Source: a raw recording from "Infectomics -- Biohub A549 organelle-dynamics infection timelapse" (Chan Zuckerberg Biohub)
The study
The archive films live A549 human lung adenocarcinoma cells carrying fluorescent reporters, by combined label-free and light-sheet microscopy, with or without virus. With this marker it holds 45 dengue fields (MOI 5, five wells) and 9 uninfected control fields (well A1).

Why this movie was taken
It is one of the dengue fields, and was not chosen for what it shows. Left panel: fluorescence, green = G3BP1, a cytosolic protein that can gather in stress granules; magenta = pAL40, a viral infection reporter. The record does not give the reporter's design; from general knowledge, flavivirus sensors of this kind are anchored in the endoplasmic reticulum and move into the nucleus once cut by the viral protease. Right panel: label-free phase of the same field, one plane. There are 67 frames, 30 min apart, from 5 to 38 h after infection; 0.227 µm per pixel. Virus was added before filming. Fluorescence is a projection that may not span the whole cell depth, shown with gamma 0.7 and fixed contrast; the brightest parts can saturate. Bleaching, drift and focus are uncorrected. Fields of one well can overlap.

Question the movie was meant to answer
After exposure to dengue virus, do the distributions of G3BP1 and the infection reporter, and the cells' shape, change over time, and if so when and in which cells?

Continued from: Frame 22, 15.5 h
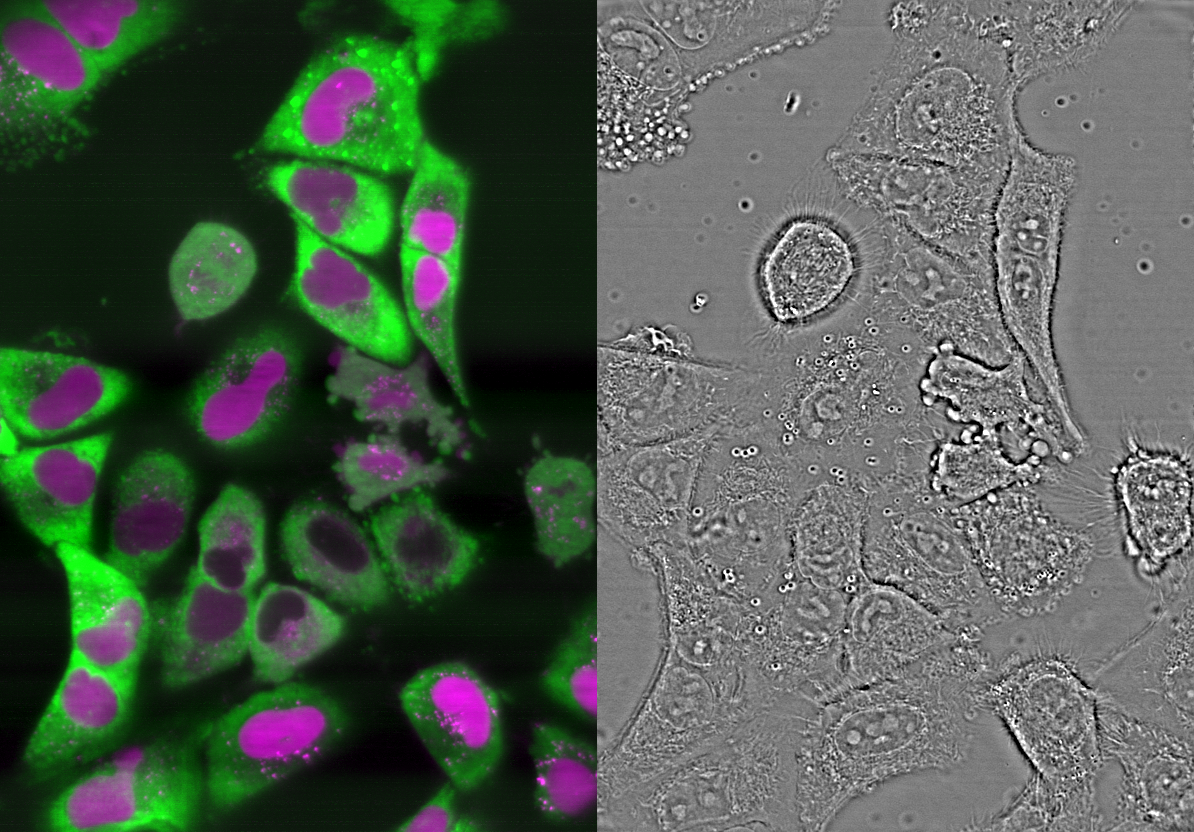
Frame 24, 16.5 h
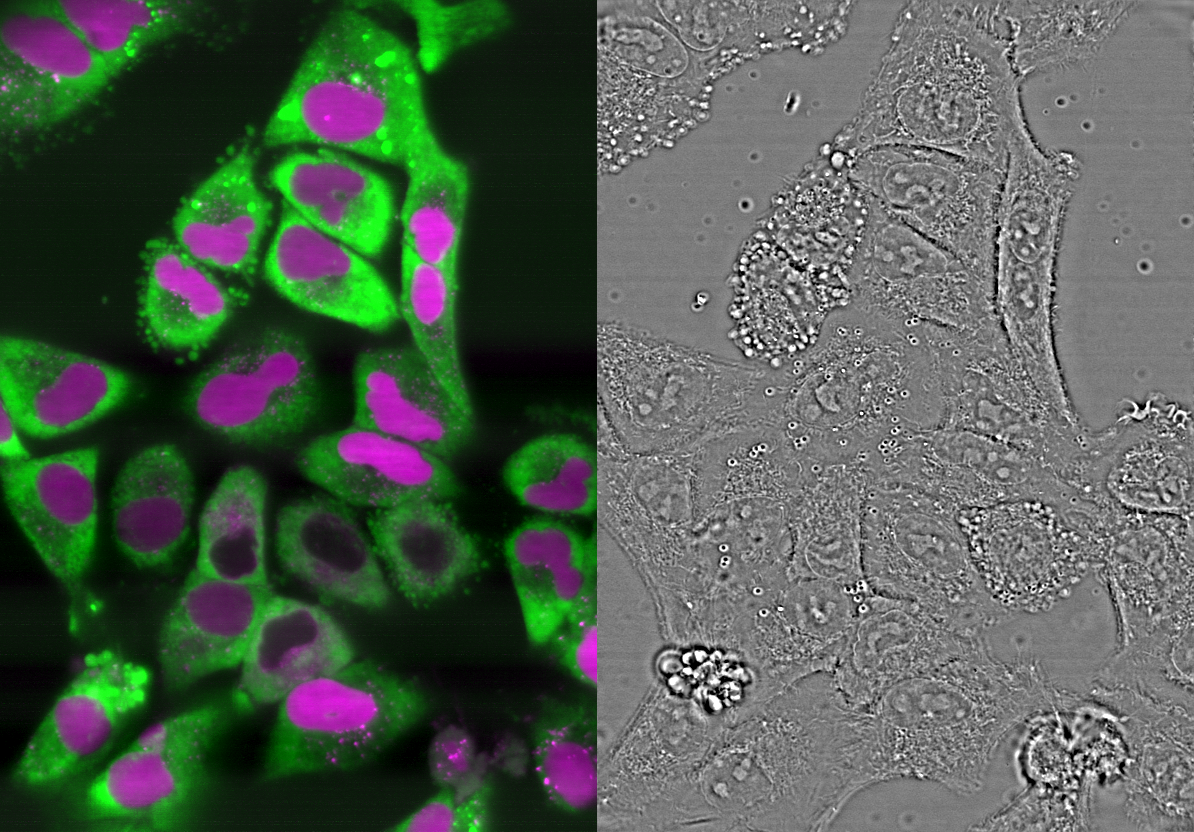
A daughter of the tailed lower-left cell probably dies by apoptosis. It is still spread at 16 h, but by 16.5 h it has collapsed into a tight, phase-bright cluster of G3BP1-rich blebs with no distinct nucleus, leaving fragments along its former attachment. The neighbouring teardrop daughter remains spread; the dying cell's own sister left the field around 12 h. Its nucleus carried about ten times the cytoplasmic pAL40 until 16 h, so the viral protease had probably been active for hours. That links death to an infected cell but does not show that infection killed it.

The three mitoses complete, and the daughters of the central, upper-left and right-edge cells already have pAL40-labelled nuclei by 16 h. Nuclear reimport of an existing cleaved pool can therefore take less than 30 minutes. The lower-right cell rounds at 16 h with dispersed nuclear pAL40 and appears as two blebbing bodies by 16.5 h, probably another division.

The uppermost cell's G3BP1 spots persist, becoming fewer and larger, some beside the nucleus. Coalescing granules fit best, since phase shows no matching blebs.

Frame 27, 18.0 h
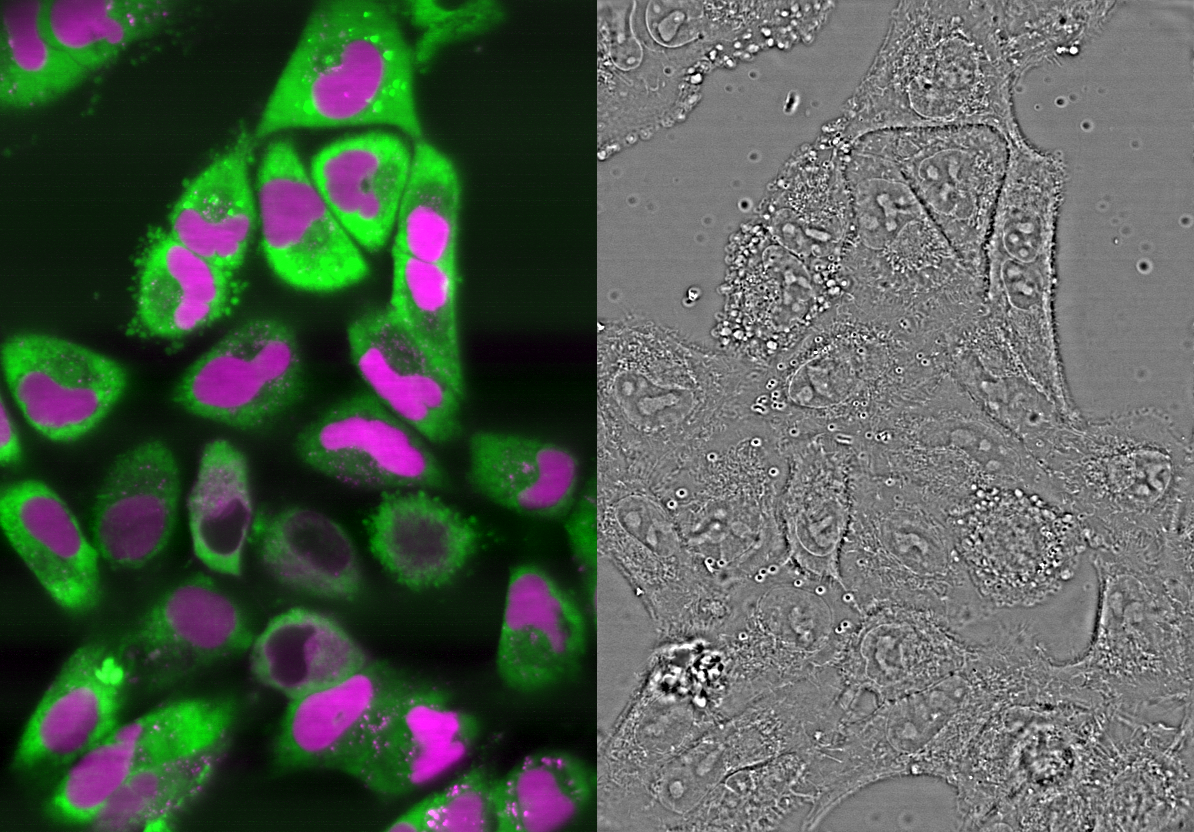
Several interphase nuclei fold inward, and pAL40 is still spreading to the nuclei of cells that lagged. In the uppermost cell and the large left cell, nuclei go from oval to bean-shaped, and in one of the oval cell's two daughters the nucleus becomes a horseshoe as the pair turns from stacked to side by side. In other work, flaviviruses reorganise the ER into a toroidal compartment around the microtubule-organising centre [PMC8699624], which could press on the nucleus; crowding, migration or the centrosome-Golgi region could do the same, and uninfected fields also contain notched and lobed nuclei, so folding alone does not mark infection.

The two daughters of the central cell that divided at 10-10.5 h convert late: between 16.5 and 18 h their nuclear-to-cytoplasmic pAL40 ratios rise from about 3 to 5 and 8. In the lower central cell, one of the sphere's daughters, pAL40 stays in the cytoplasm and fills a deepening nuclear notch while the nucleus stays dim.

The apoptotic cell breaks up, its G3BP1-rich blebs reduced to small remnants by 18 h. The lower-right division completes: bright nuclear pAL40 reappears by 17 h, and the cells flatten by 18 h.

The uppermost cell keeps its round G3BP1 spots, now smaller and gathered closer to the nucleus, which further favours granules over blebs.

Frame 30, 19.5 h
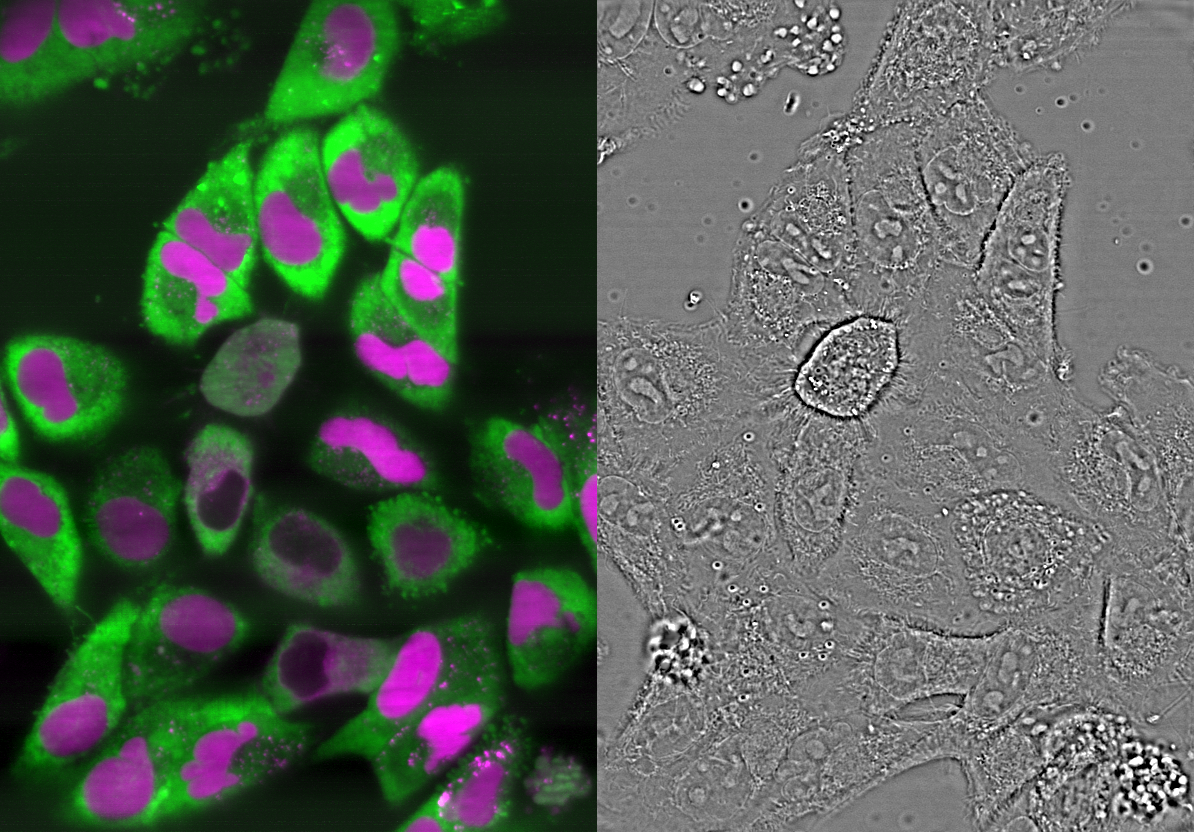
Three neighbouring central cells stand out because their pAL40 has not moved: nuclei hold 0.5 to 0.8 times the cytoplasmic signal, close to the 5 h pattern and to uninfected cells. In the lower central cell the cytoplasmic pool fills the nuclear notch and extends into the stretching cytoplasm; in the cell above it a patch sits next to a shallow dent. Both fit uncut, ER-anchored reporter, so these are the cells least likely to have active viral protease, whether uninfected or infected late.

Lineage does not fix this fate. The middle of the three and the cell to its right are sisters from the 9-9.5 h division, yet the right-hand sister's nuclear ratio doubles from 1.6 at 18 h to 3.3 at 19.5 h. The other two are the sphere's daughters, and both stay dim.

Nuclear deformation is reversible elsewhere: the upper central dumbbell nucleus becomes oval by 19 h, then the cell rounds on retraction fibres as pAL40 disperses, probably entering mitosis. A lower-right cell with pAL40 puncta collapses into phase-bright blebs between 18.5 and 19 h, probably apoptosis.

The uppermost cell's G3BP1 spots largely disappear while the cell stays spread, as reversible granules would.

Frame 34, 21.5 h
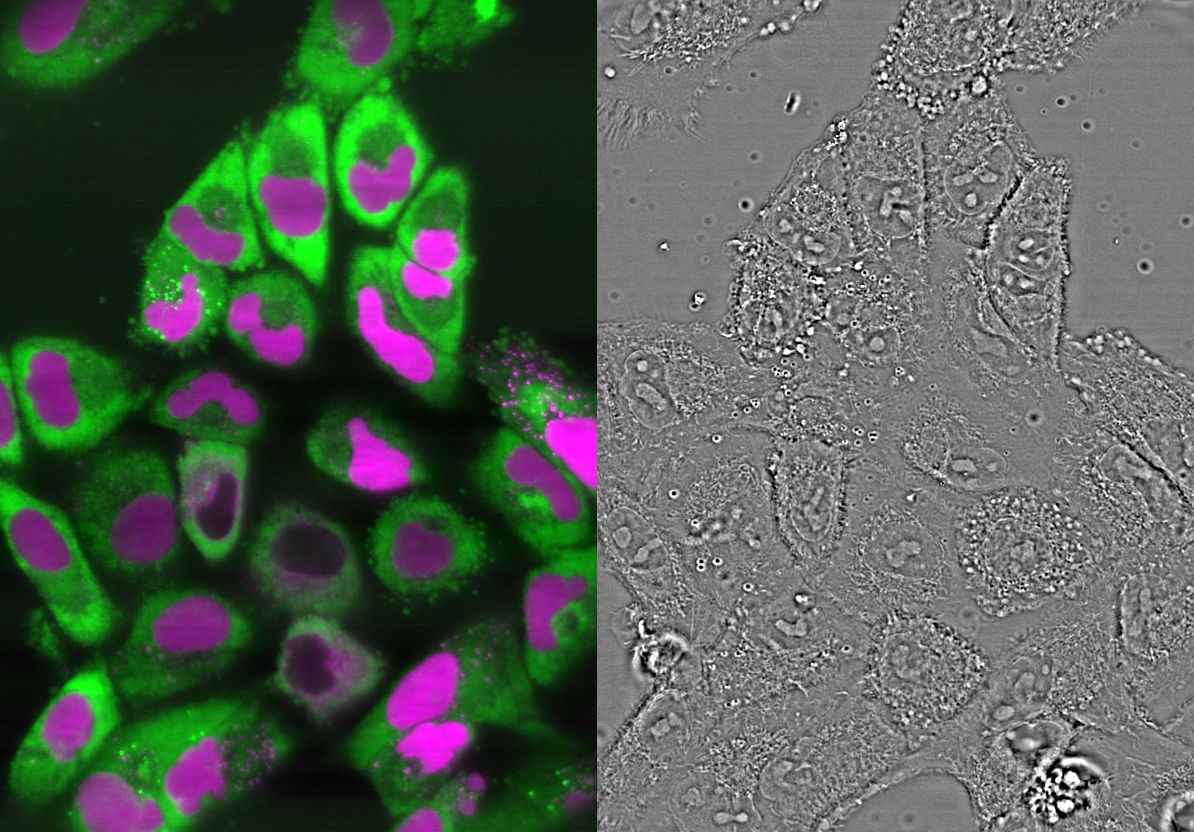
The strongest G3BP1 change so far occurs in the lower of the packed upper-left pair, the daughters of the large upper-left cell. By 20.5 h bright spots appear around its nucleus; they persist to 21.5 h as the cell contracts, its nucleus folds and its diffuse cytoplasmic G3BP1 looks weaker. Stress granules drawing on the soluble pool are plausible, but phase shows a granular, blebbing surface, so early injury remains an alternative. Its nucleus is strongly labelled with pAL40, so this response arises in a cell where the viral protease has probably been active.

The rounded cell divides by 20 h, and both daughters have strongly labelled nuclei by 20.5 h. Their nuclei become notched within another hour, so folding follows division and crowding as well as any effect of infection.

The three central dim-nucleus cells keep pAL40 in the cytoplasm without dividing, while the sister beside the middle one reaches about six times its cytoplasm. The lowest withdraws its extension and becomes compact, its pool still against the nucleus. A visible cytoplasmic pool makes low reporter a weak explanation; little cleavage fits better.

A puncta-rich lower-right cell collapses into fragments between 20.5 and 21 h, probably apoptosis of unknown cause.

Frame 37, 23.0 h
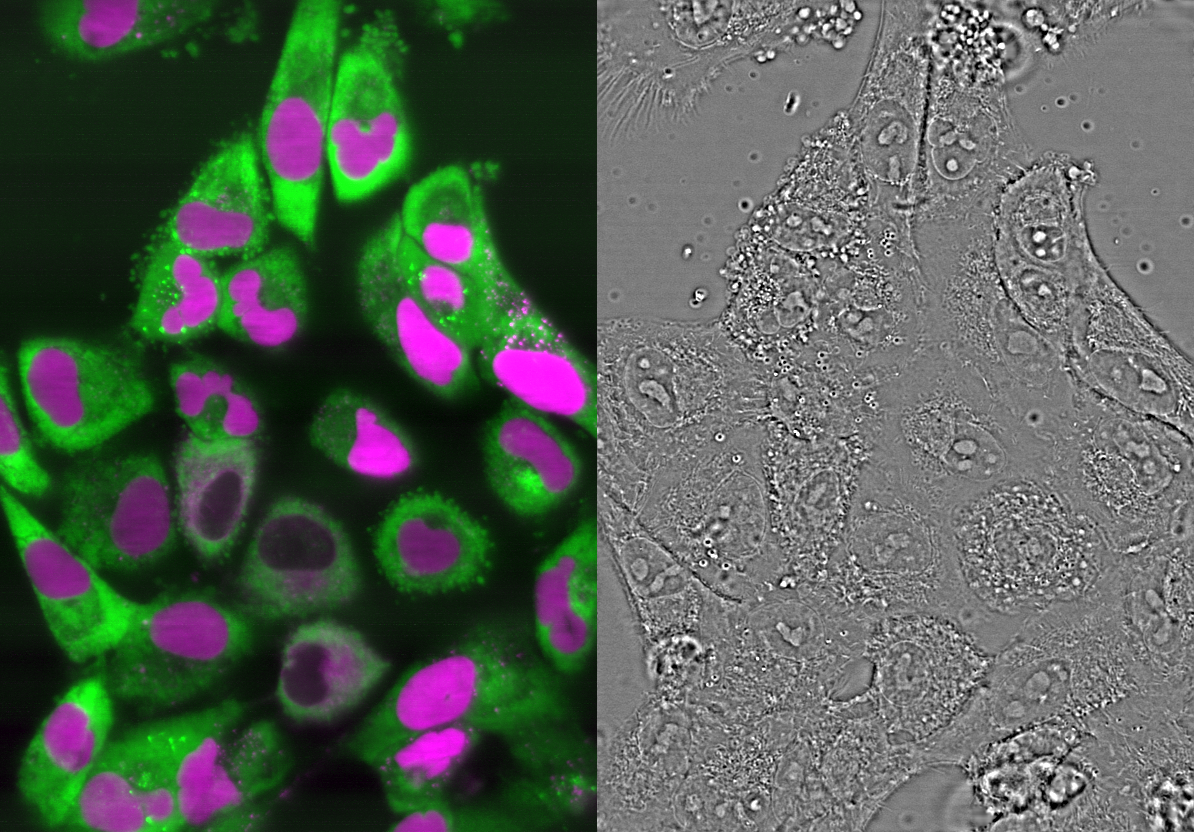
Compact G3BP1 spots now occur in several cells, making a local stress response more plausible. In the small middle cell of the upper-right trio, spots appear around the nucleus by 22 h and persist at 23 h while the cell stays attached. In the lower cell of the packed upper-left pair, spots enlarge at 22 h, then shrink and thin out as the cell re-spreads and diffuse G3BP1 recovers. That fits stress granules dissolving, though vesicles or blebs remain possible. A different change appears in the bean-nucleus cell below the trio: from 22 h G3BP1 gathers into a diffuse patch in the nuclear hollow, perhaps around a remodelled ER or centrosomal region.

All of these cells have strongly pAL40-labelled nuclei. The three dim-nucleus cells keep cytoplasmic pAL40, now a clearer patch below the middle one's nucleus, in a network with a nuclear rim as in uninfected cells, and they form no spots. G3BP1 condensation so far therefore tracks cells with cleaved reporter.

The uppermost cell collapses into phase-bright, G3BP1-containing blebs by 22 h, probably apoptosis, and its slender neighbour elongates into the vacated space. The puncta-rich right-edge cell extends along the trio.

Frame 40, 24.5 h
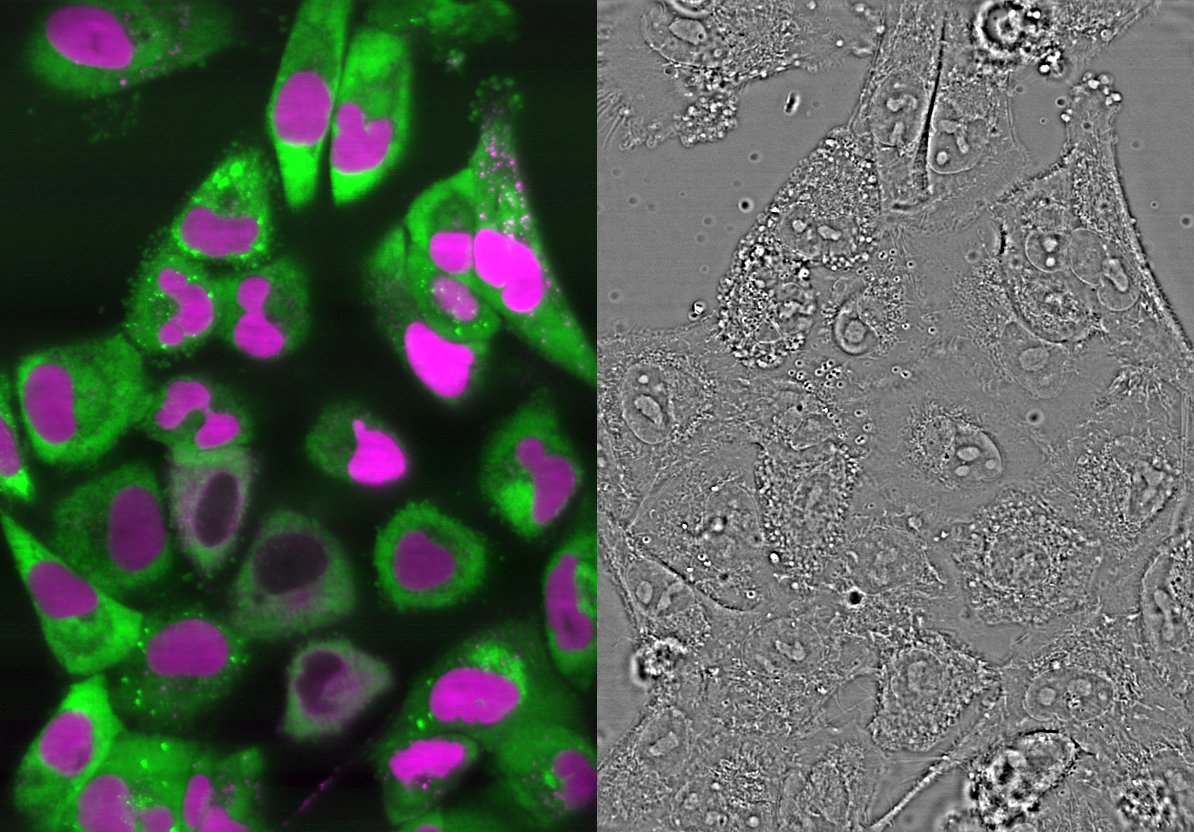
G3BP1 is condensing in more cells, so the stress-like response is spreading but remains patchy. In the upper cell of the packed pair, spots multiply around the nucleus from 23.5 h and include a large round body by 24.5 h. Stress granules could coalesce this way, but the largest body and the refractile beads along its edge could also be blebs. Bright spots also appear in the lower-right cell with a strongly labelled nucleus and in a lower-left central cell. In uninfected fields such spots stay rare, so the response is probably tied to virus exposure.

The small middle cell of the trio keeps its spots while its nuclear pAL40 fades and becomes mottled without mitotic rounding. Since cleavage should feed the nucleus, this loss does not point to protease; stress-impaired import, leakage, overlap by the migrating neighbour or movement out of the imaged depth could explain it, and cytoplasmic pAL40 does not clearly rise.

The right-edge cell migrates along the trio, pAL40 puncta filling its leading extension as its nucleus follows and indents. The three dim-nucleus cells remain without clear G3BP1 spots, consistent with little viral protease activity.

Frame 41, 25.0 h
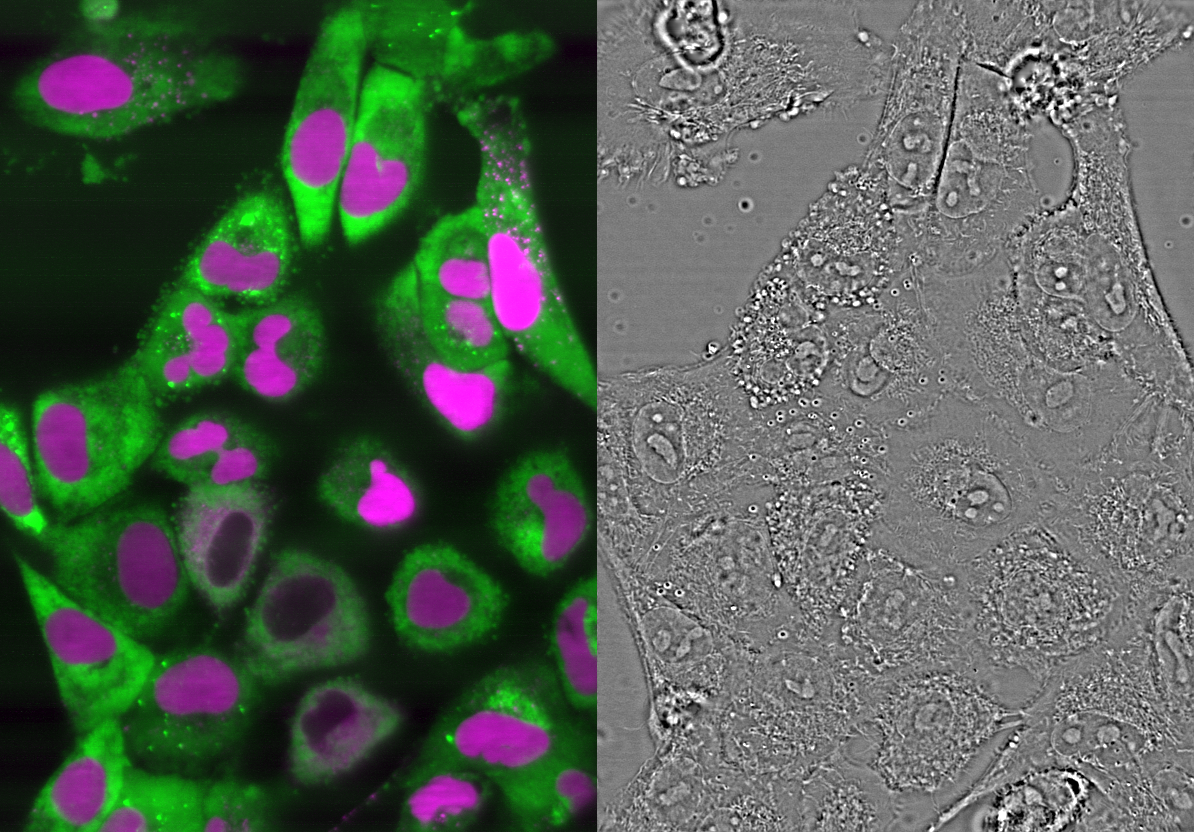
The G3BP1 condensates persist but are remodelling, so the stress-like state continues without clearly spreading. In the upper cell of the packed pair, the large round body becomes irregular while perinuclear spots remain, and the refractile beads along its edge thin out in phase. Because the spots outlast many of the beads, surface blebs probably do not explain them all, though a focus change could contribute. The lower cell of the pair keeps its spots, now also in the hollow of its folded nucleus.

The trio's small middle cell has a somewhat stronger, more even nuclear pAL40 signal. This partial recovery suggests that the earlier fading came from shifting overlap or position within the imaged depth rather than loss of reporter. Its G3BP1 spots persist around the nucleus.

The right-edge cell's nucleus becomes a smooth oval, showing that its indentation was reversible, as its puncta-filled front bends toward the upper slender cell. The three dim-nucleus cells keep cytoplasmic pAL40 and no clear spots, whereas almost every other measured nucleus holds several times the pAL40 of its cytoplasm. Two infection states, or two stages of one, now coexist side by side.

